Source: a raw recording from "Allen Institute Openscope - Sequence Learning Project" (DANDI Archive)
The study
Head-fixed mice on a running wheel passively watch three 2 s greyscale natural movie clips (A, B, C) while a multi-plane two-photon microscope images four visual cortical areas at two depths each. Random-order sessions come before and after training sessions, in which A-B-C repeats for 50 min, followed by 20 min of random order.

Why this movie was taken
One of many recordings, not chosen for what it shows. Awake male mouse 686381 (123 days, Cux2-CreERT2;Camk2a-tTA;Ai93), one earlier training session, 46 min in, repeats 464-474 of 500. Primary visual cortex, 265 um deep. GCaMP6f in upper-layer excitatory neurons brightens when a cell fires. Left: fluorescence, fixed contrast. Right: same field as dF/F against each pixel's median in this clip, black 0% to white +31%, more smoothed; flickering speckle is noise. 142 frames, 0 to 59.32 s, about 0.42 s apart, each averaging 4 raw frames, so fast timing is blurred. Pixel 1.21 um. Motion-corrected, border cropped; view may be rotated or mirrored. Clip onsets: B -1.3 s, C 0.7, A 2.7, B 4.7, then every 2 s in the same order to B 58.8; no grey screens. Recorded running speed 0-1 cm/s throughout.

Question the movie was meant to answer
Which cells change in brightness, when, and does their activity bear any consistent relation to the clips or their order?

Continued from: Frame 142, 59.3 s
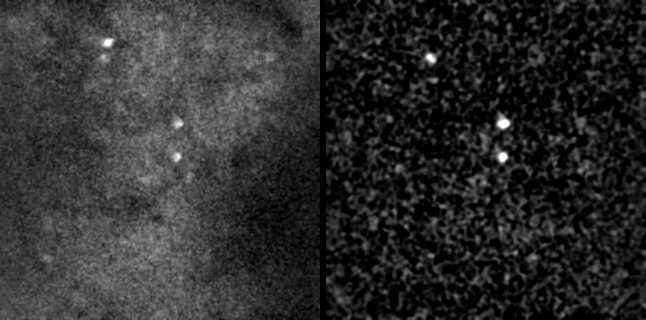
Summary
Upper-layer excitatory neurons in V1 receive visual, recurrent and feedback input; spiking admits calcium, which GCaMP6f reports as a brief glow. In this nearly still mouse, most fired sparsely, in bursts of about a second or less, a few at a time; at least five cells coincided at 50.9 s. One sparse-tissue cell was the exception. After a brief flash late in the first A (4.6 s), it had prolonged activity across A-to-B at 10.1-12.2, 16.4-19.8 and 22.3-23.6 s, the last continuing through C to about 26.9 s. It was then flat until a weak return at 40.8 s and a short one at 45.9 s. Its neighbour 18 um away is a separate cell that fired late in C (20.2, 38.3 s). B-phase firing near the brightest body came from several different cells, and the two vessel-side bursts (41.7-42.1 and 53.9-54.7 s) from two cells 23 um apart.

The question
Partly. The strongest single-cell case is the A-to-B cell: some late-A or B-onset activity on six of ten passes, strong on three consecutive ones. Other cells repeat at one phase only about twice in ten: late B (6.3, 30.3 s, same site), mid-B beside the brightest body (35.3-36.6, 41.7 s), B-to-C (24.8, 54.7 s), late C (20.2, 38.3 s), and a mid-field cell from late A into B (28.2-29.4, 58.5-59.3 s), which also fired in C at 55.5 s. With many active cells, chance could supply such pairs. Diffuse signal is the one consistent relation: it rose 2-6% above its median in early B on every pass and stayed low late in A, and clip phase accounts for over half its variance. It is not proof of neural coding, because screen light may contribute heavily. Order is untestable here because A-B-C never changes.

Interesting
First, the A-to-B cell's prolonged bursts cluster within about 15 s. Its later return at the same site argues against its having left the plane for good. Adaptation, changing excitability or arousal could explain the cluster, and so could chance. I am confident of the clustering, less of its cause. Track this cell across all 500 repeats with pupil size, then in random order.

Second, the clip-locked diffuse signal is nearly as large in the vessel shadow as in bright neuropil (about 0.8 against 1.05 of the field average), whereas its unlocked fluctuations scale with tissue brightness (about 0.6 against 1.35). Added screen light should be uniform, so it is probably a large part of the locked signal, with some neuropil drive. A similar profile appears in another mouse's anteromedial area under random order, so learned order is not needed for it. Lateral shifts stayed under 0.4 um and fine texture did not change with the diffuse steps, so motion is a weak explanation, though small axial shifts remain possible. Compare it with clip luminance and a recording with the laser off.

Third, the brightest body stays bright and compact, without the dark nucleus seen in the active cell at 29.4 s. Its raw display is saturated, but its dF/F shows only one modest rise, to about 18% at 29.9 s. Indicator overload or poor health is possible, as nuclear-filled GCaMP cells elsewhere show aberrant calcium dynamics [PMC9699699]. My confidence is low. Unsaturated traces, a z-stack and nuclear staining would test it.

